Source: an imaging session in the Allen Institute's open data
# When a mouse runs, deep inhibitory cells level off while those near the cortical surface keep climbing

Running is known to excite the inhibitory neurons of visual cortex. In this mouse it excited them at all depths at once, and then their paths divided. Cells about 300 µm down levelled off within a second, while the calcium signal of cells in the top 80 µm climbed for more than four seconds, to about twice the height. Meanwhile a small group, 7% of the inhibitory cells, gave one burst and subsided, although the mouse kept running.

The same small group burst whenever the picture on the screen changed. When the screen finally went blank, the burst cells were quiet and another set of cells reached their highest sustained activity of the session. What looks like a single "running signal" therefore contains groups of inhibitory cells with different time courses, and what the eye sees appears to shift the balance between them.

## The circuit and the experiment

Other work divides cortical inhibitory neurons into a few families. Parvalbumin cells inhibit the cell bodies of excitatory neurons. Somatostatin cells, driven by local excitatory activity, inhibit dendrites and other inhibitory cells. VIP cells and somatostatin cells inhibit each other. In layer 1, just under the surface, NDNF cells give prolonged inhibition to the tips of dendrites, and in auditory cortex somatostatin cells tightly control their sensory responses (Abs et al., 2018, Neuron).

Here all inhibitory families carried the calcium indicator jGCaMP8s, so **any family name given to a cell below is a guess**. The recording covers 606 cells in a 400 µm square of primary visual cortex, in eight planes from 40 to 320 µm deep, sampled 10.7 times a second. Activity is given as ΔF/F, the fractional rise in fluorescence over baseline. It is corrected for neuropil, the mesh of labelled axons and dendrites around each cell.

The mouse, a water-restricted five-month-old female, was at the first stage of training on a change-detection task. For 15 minutes a stationary grating switched between vertical and horizontal about every 7 seconds. Each of the 122 switches brought a free drop of water 0.11 s later. The screen was blank for 20 s at either end. The orientation names, the stationary pattern and the blank screen follow the standard protocol, since the images were not stored.

The mouse showed no sign of linking switches to water. She licked 0.96 times in the second before a switch and 0.66 times in the second after the drop, no reliable difference. Once she let 19 drops pass without a lick. She ran 41% of the time, typically at 34 cm/s, in bouts with clean starts and stops, and 79% of her licks came while running. This is the circuit before the task has any evident meaning.

## 1. Running recruits nearly nine cells in ten

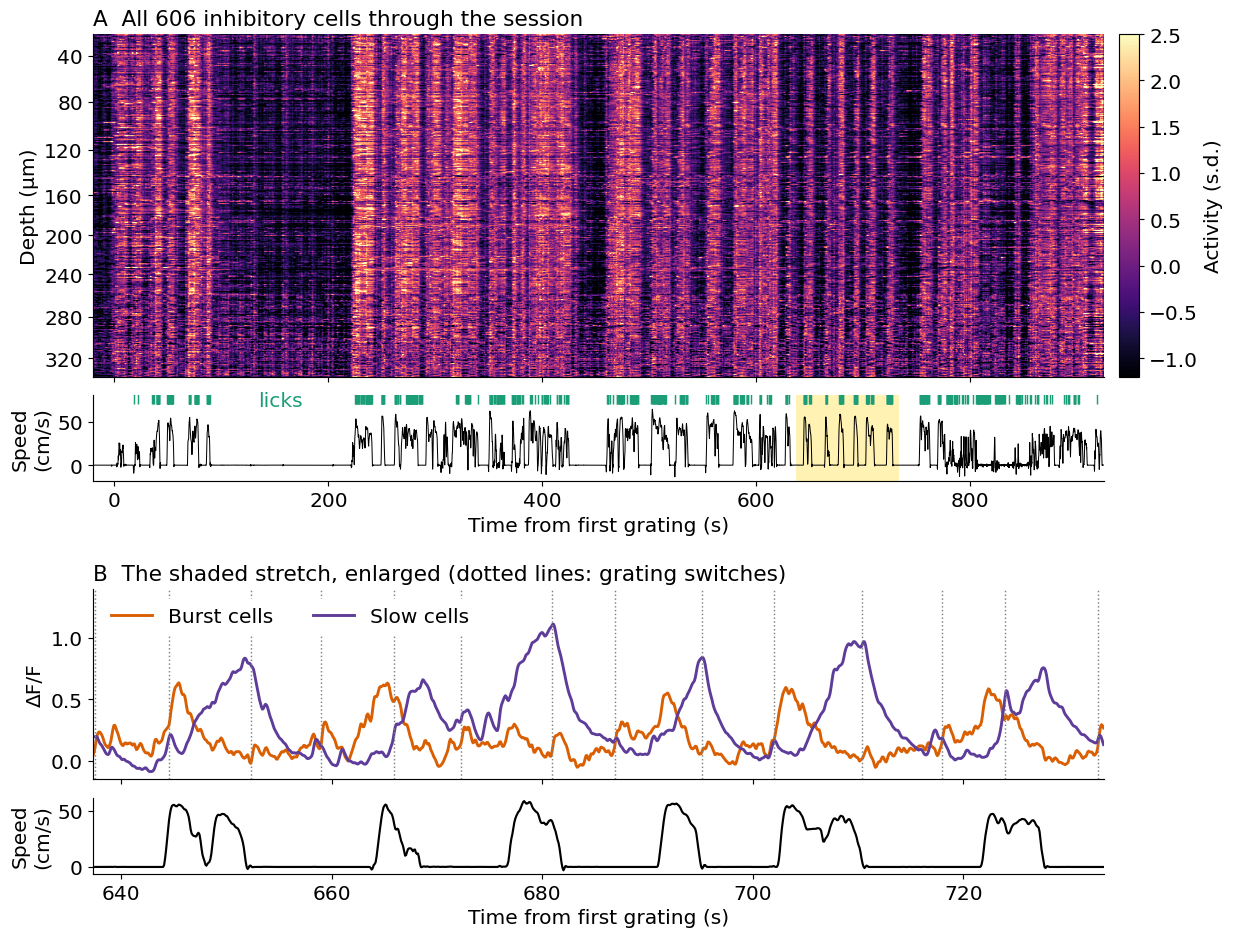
The bright bands in panel A cross every depth and line up with running. Of the 606 cells, 536 (88%) rose with running by more than time-shifted comparisons allow. Only 13 fell, eight of them in the deepest plane. Mean ΔF/F was 0.12 during stillness and 0.54 during running, and one shared fluctuation accounted for 42% of all variance.

This activity was dense and slow. At a given moment 53% of cells were clearly above their noise during running, against 15% during stillness. The typical cell had three large calcium events a minute, each about 0.9 ΔF/F high and 3 s wide, presumably long trains of spikes. Only 28 cells had the strongly skewed profile of rare peaks on a quiet baseline.

In held-out stretches of the session, running uniquely explained 38% of the typical cell's variance at 40–80 µm, and the gratings 5%. At 320 µm the shares were nearly even, 17% and 14%. Licking added nothing beyond running at any depth. During one half-minute with 34 touches of the spout and almost no running, the population stayed at its resting level of 0.12.

Broad recruitment during visual stimulation is a known result (Pakan et al., 2016, eLife). A likely driver is acetylcholine, whose cortical axons stay active through a run (Reimer et al., 2016, Nature Communications). Activity here began to rise about a second before forward running, which suggests that arousal or preparatory movement is part of the cause.

## 2. The upper cells keep climbing for seconds

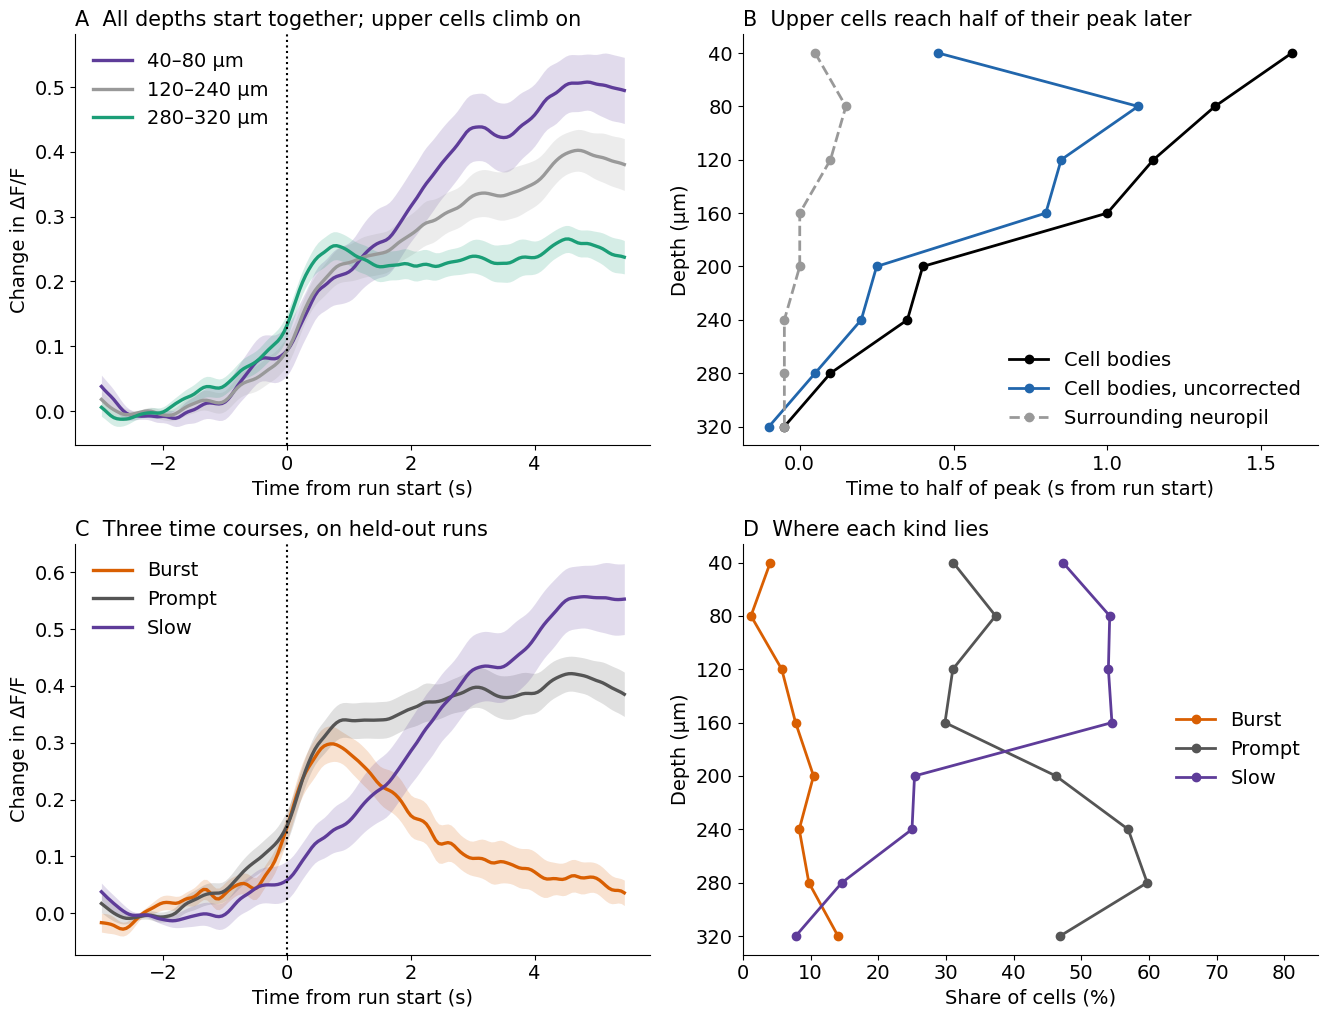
Across 22 sustained runs from rest, all depths began to rise at about the same moment (panel A; shading is the standard error). About one second in, the top two planes had gained 0.20 ΔF/F and the bottom two 0.24, no reliable difference. The deep cells then levelled off at 0.25, whereas the upper cells climbed to 0.47 by four seconds, even though speed peaked within the first two. The upper cells gained more over this stretch in 20 of the 22 runs.

The time to half of peak activity therefore fell with depth (panel B). It was 1.6 s at 40 µm, 1.0 s at 160 µm, 0.4 s at 200 µm and about zero at 320 µm. The gap between the top two and bottom two planes was about 1.4 s, with a 95% interval of roughly 0.5 to 2.2 s.

The gradient reflects a changing mixture of cells (panels C and D). Comparing activity about one second and about four seconds into a run gives three kinds:

- **Slow cells** (221) had less than half their later response at one second. They made up 52% of cells down to 160 µm and 11% at 280–320 µm.
- **Prompt cells** (247) rose at once and stayed up.
- **Burst cells** (45) rose at once and then lost more than half of their response.

The other 93 fitted none of these. The kinds are divisions of a continuum, but a cell's place on it was stable: its late-versus-early bias correlated at 0.86 between alternate runs.

The neuropil rose promptly at every depth. That argues against tissue movement or blood flow as the source of the gradient, and it means that inhibition near the surface need not arrive late, since the neuropil includes inhibitory axons. Before neuropil correction the gap between depths was half as large, 0.7 s, although slow cells were still slow, reaching half height at 1.85 s.

Part of the slowness may belong to calcium. Slow cells were brighter than the rest, and abundant indicator can slow a signal, although bright deep cells were still fast (0.1 s). They also faded slowly when a run ended, halving in 1.8 s against 1.2 s for prompt cells. Allowing for a calcium decay of a second or more shrank the gap between depths to 0.2–0.4 s, yet the upper cells still held or increased their activity while the deep cells levelled off or fell. The shift toward the surface during a run is therefore more secure than any lag in spiking.

By position, the slow cells may be layer 1 cells and VIP cells. They may integrate a slowly building neuromodulatory input, or something may restrain them early in a run. The burst cells are a candidate for that role.

## 3. A small group marks both the start of a run and a change of picture

Burst cells peaked 0.8 s into a run. On runs not used to select them, their response fell from 0.29 ΔF/F at one second to 0.07 at four, and the fall remained at matched running speeds. The same criteria applied at shifted times picked out two cells or fewer in 95% of attempts. They were scarce near the surface: 4 of 163 cells at 40–80 µm, against 18 of 146 at 280–320 µm. They burst at nearly every run start, including those with no grating switch close by.

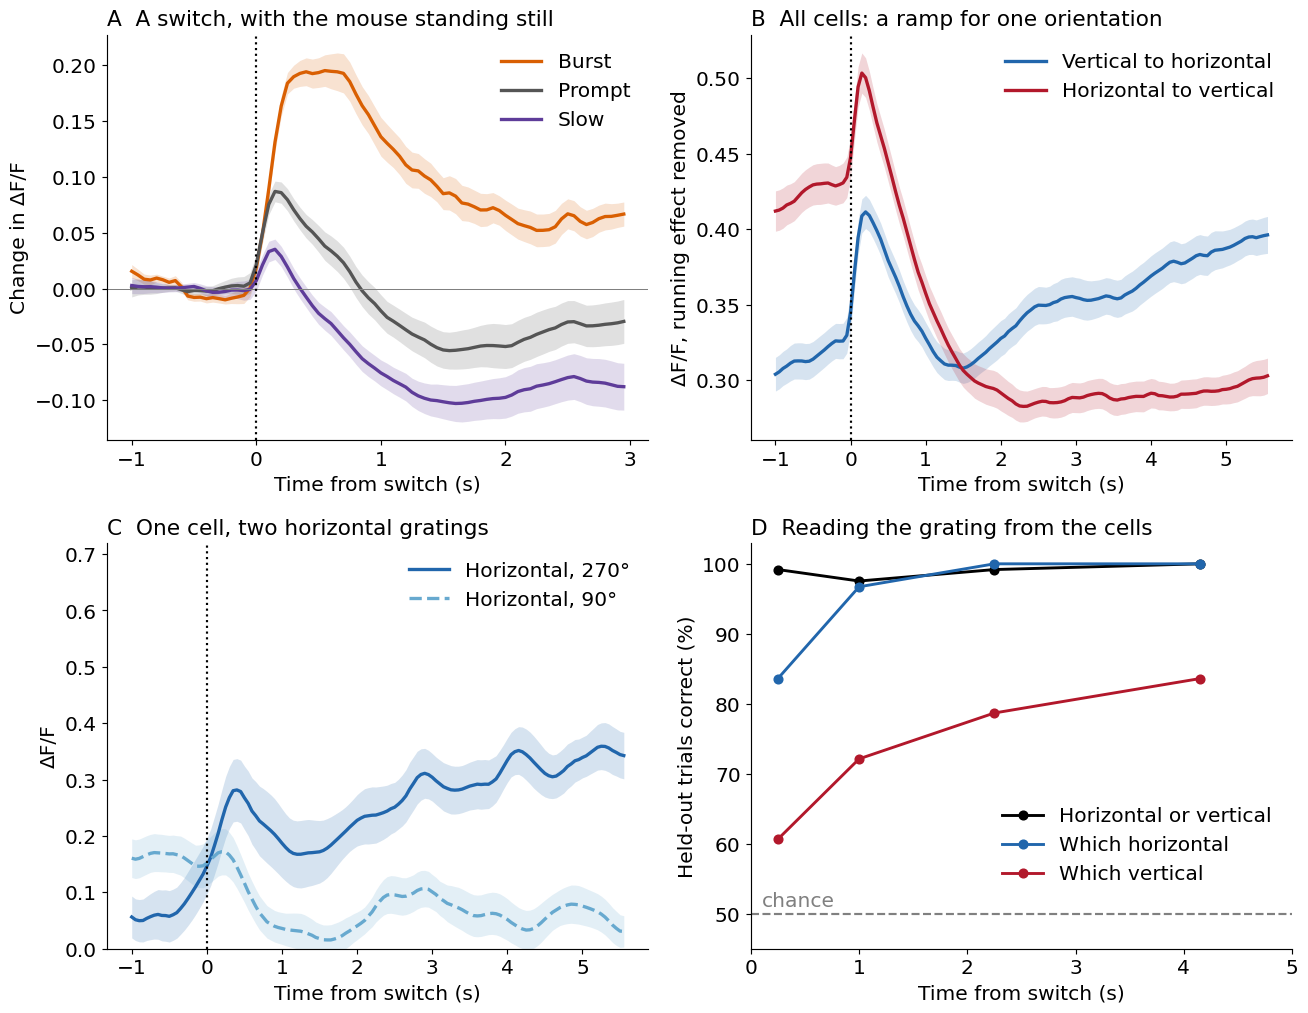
Although defined only by running, these cells also gave the largest response of the three kinds to a switch (panel A). They rose after 117 of the 122 switches. When the mouse stood still throughout, they rose after 37 of 38, by 0.18 ΔF/F.

Their response stood out from a briefer one that was widespread. In all, 377 cells (62%) rose just after a switch, including over 80% of those at 200–280 µm and about 40% in the top two planes. This common response reached half height in roughly 50 ms, before the water arrived, so its onset is visual. It was larger during running than stillness (0.10 against 0.06). Prompt and slow cells peaked within 0.2 s, whereas burst cells held their peak beyond half a second.

The burst cells may need a pattern on the screen. Their activity was about 0.01 during both blank periods, against 0.11 in a still mouse facing a grating, although in these dim cells the difference appears only after neuropil correction. The one run that began from rest in front of the blank screen drew little burst. It was a slow start, however, and three slow starts with a grating drew even less.

Their depth and their apparent preference for contrast suggest somatostatin cells. Those cells respond to locomotion during visual stimulation but much less in darkness (Pakan et al., 2016). My guess is that the run-start burst is a visual response renewed. Either arousal abruptly raises the gain of an adapted circuit, or an eye movement shifts the bars on the retina. Without eye measurements the two cannot be separated.

## 4. Burst cells and slow cells take turns, but may not inhibit each other

The two groups take turns on single runs, as the enlarged stretch in the first figure shows. They also diverge after a switch. With the mouse still, slow cells gave a small blip and then fell 0.10 ΔF/F below their previous level, dipping on 33 of 38 switches.

Across about 30 run starts, a larger burst went with a smaller rise of the slow cells (r about −0.5, allowing for speed, time in the session and starting level). When slow cells were already active before a run, the burst was smaller (rank correlation about −0.4).

Mutual inhibition would produce this pattern, and it has been proposed for VIP and somatostatin cells in this area (Millman et al., 2020, eLife). Two observations call for caution. First, much of the opposition depends on neuropil correction. Without it, a larger burst no longer reliably predicted a smaller rise, and the groups' moment-to-moment correlation, with running and gratings accounted for, went from about −0.4 to zero.

Second, the dip did not follow the burst. When the mouse had been still for at least ten seconds, switches to horizontal drew the larger burst (0.24 against 0.15) but no dip, whereas all 12 switches to vertical drew a dip, averaging 0.12. Only during running were the two dips alike. At rest, then, the slow cells probably fall mainly because they lose the horizontal grating that was driving them.

## 5. A ramp that resembles anticipation follows only one orientation

Between 3 and 5 s after a switch, with running accounted for, 300 cells were more active for horizontal gratings and 51 for vertical. Shuffled labels almost never produced more than two such cells. The bias held when the mouse was still, with mean activity of 0.16 for horizontal and 0.05 for vertical. With stationary bars, it could reflect where they fell as well as their orientation.

This preference built up slowly (panel B of the grating figure). After the initial response and dip, the population climbed by 0.075 ± 0.010 ΔF/F over about 3.5 s in front of an unchanging horizontal grating. Slow cells climbed twice as much. In front of a vertical grating there was no net climb (−0.010 ± 0.014), although that period always includes the fading of the preceding horizontal response.

A rise toward the next reward could be read as expectation, and in trained mice VIP cells do ramp when an expected image is omitted (Garrett et al., 2020, eLife). Here, however, both orientations led to the same water and only one produced a clear ramp. The more probable mechanism is sensory: horizontal bars may supply a steady drive, which emerges as inhibition triggered by the switch wears off. Ramps in passively stimulated mice have likewise been traced to relaxation from the preceding stimulus (Huang et al., 2026, Science Advances). Whether the ramp grew with experience is unclear, because its change over the session depends on how running is accounted for.

## 6. A third of the cells distinguish two gratings of the same orientation

Each orientation came in two versions, rotated 180° from each other. For a stationary grating, this should change only where the light and dark bars fall. A cell that pooled many excitatory neighbours indiscriminately should hardly respond to the difference.

Yet 207 cells (34%) distinguished the two horizontal gratings seconds after the switch, typically by 0.20 ΔF/F (panel C shows one of the clearest). They split evenly, 106 for one version and 101 for the other, so the population mean showed almost nothing. The pattern across cells identified the version on all 61 held-out trials (panel D), with or without neuropil correction. Local differences in the neuropil were much smaller, but also identified it on 60 trials. Cells within 50 µm of each other shared a preference only slightly more often than chance, 54% against 50%.

Individual inhibitory cells thus carry a lasting signal about the layout of the picture, beneath their common response to running. They probably inherit it from inputs biased toward light or dark at particular places in the visual field.

The vertical pair was distinguished less well, by about 40 cells and on 51 of 61 trials. Head-fixed mice move their eyes mainly horizontally (Meyer et al., 2020, Current Biology), which would displace vertical bars while leaving horizontal ones in place. That explanation is a guess, and one check did not favour it: the vertical pair was read no better in the still mouse (82%) than in the moving one (85%).

## 7. Removing the grating uncovers another set of cells

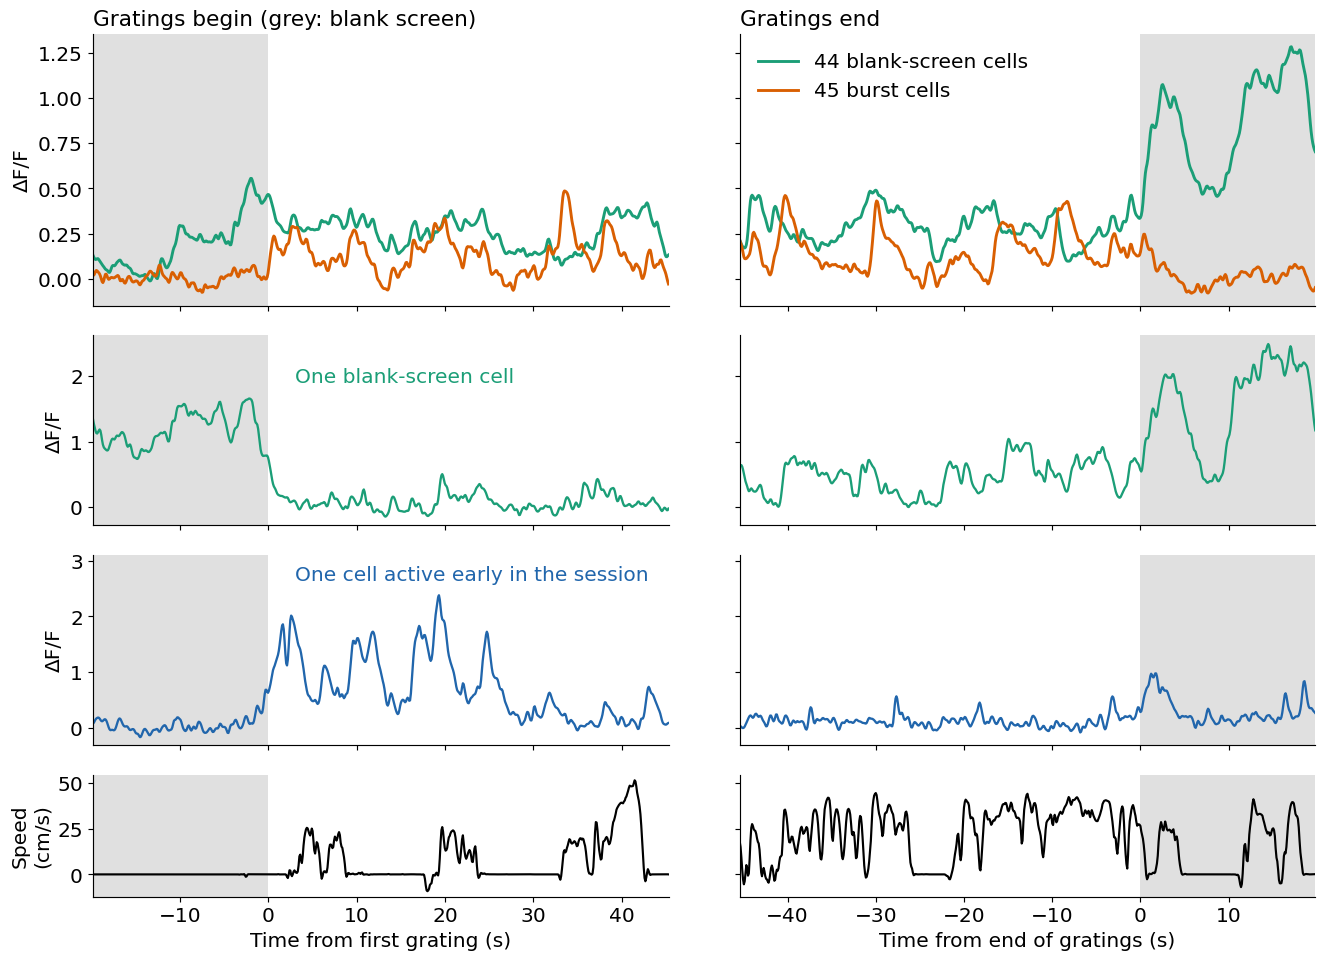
When the last grating disappeared, 44 cells (7%) became more active than in any equally long stretch of the preceding 15 minutes, and more than doubled their usual running level. Their median ΔF/F was 0.75, against 0.20 during running with gratings. The same criteria applied to 47 stretches within the session typically found one cell, and at most 17. Their uncorrected fluorescence rose 23% while the surrounding neuropil did not change.

These cells lay at all depths. Their activity lasted through the blank period and still followed behaviour, at 1.16 during a run and 0.50 during a pause, so it was more than a brief rebound. The opening blank, when the mouse did not run, gives an independent check. The group's activity was much lower then, but 34 of the 44 were more active than during stillness with gratings, compared with a third of the other cells. One cell at 160 µm averaged 1.19 on the opening blank, 0.09 over the first 25 s of gratings and 1.63 on the closing blank.

They resemble the VIP cells that are excited by locomotion and suppressed by high contrast (Millman et al., 2020). Release from the now quiet burst cells is a plausible mechanism. The evidence is limited to two 20-second periods, and water delivery stopped along with the gratings.

Five cells belonged mainly to the beginning of the session. The most extreme, at 200 µm, averaged 1.09 ΔF/F during the first 25 s of gratings and 0.10 for the remaining 14 minutes, despite faster running later. It rose briefly again when the gratings ended. It may report novelty or alarm, although its rise began just before the first grating. A milder, less certain decline touched the slow cells as a group, whose level four seconds into a run fell from 0.90 in the first seven runs to 0.70 in the last seven. Waning arousal is a possible cause, as their resting fluorescence did not fade and the focus drifted by no more than 1.5 µm.

## What this session adds

In this one mouse, the mix of active inhibitory cells depended on how long ago something had changed. The first second of a run or of a new picture favoured the burst cells, most of them below the top two planes. Several seconds of running, or of a steady horizontal pattern, favoured the slow cells near the surface. A blank screen favoured a further set. Averages over whole running periods would hide most of this.

The session cannot show the connections behind these time courses, or their effect on excitatory neurons, which were not recorded. Nor can it isolate a reward response, known in VIP cells across the cortex (Szadai et al., 2022, eLife), because every switch came with water. It does suggest two tests. The burst cells should prove to be mainly somatostatin cells. And if they restrain the upper cells, silencing them should let those cells reach their peak sooner in a run.

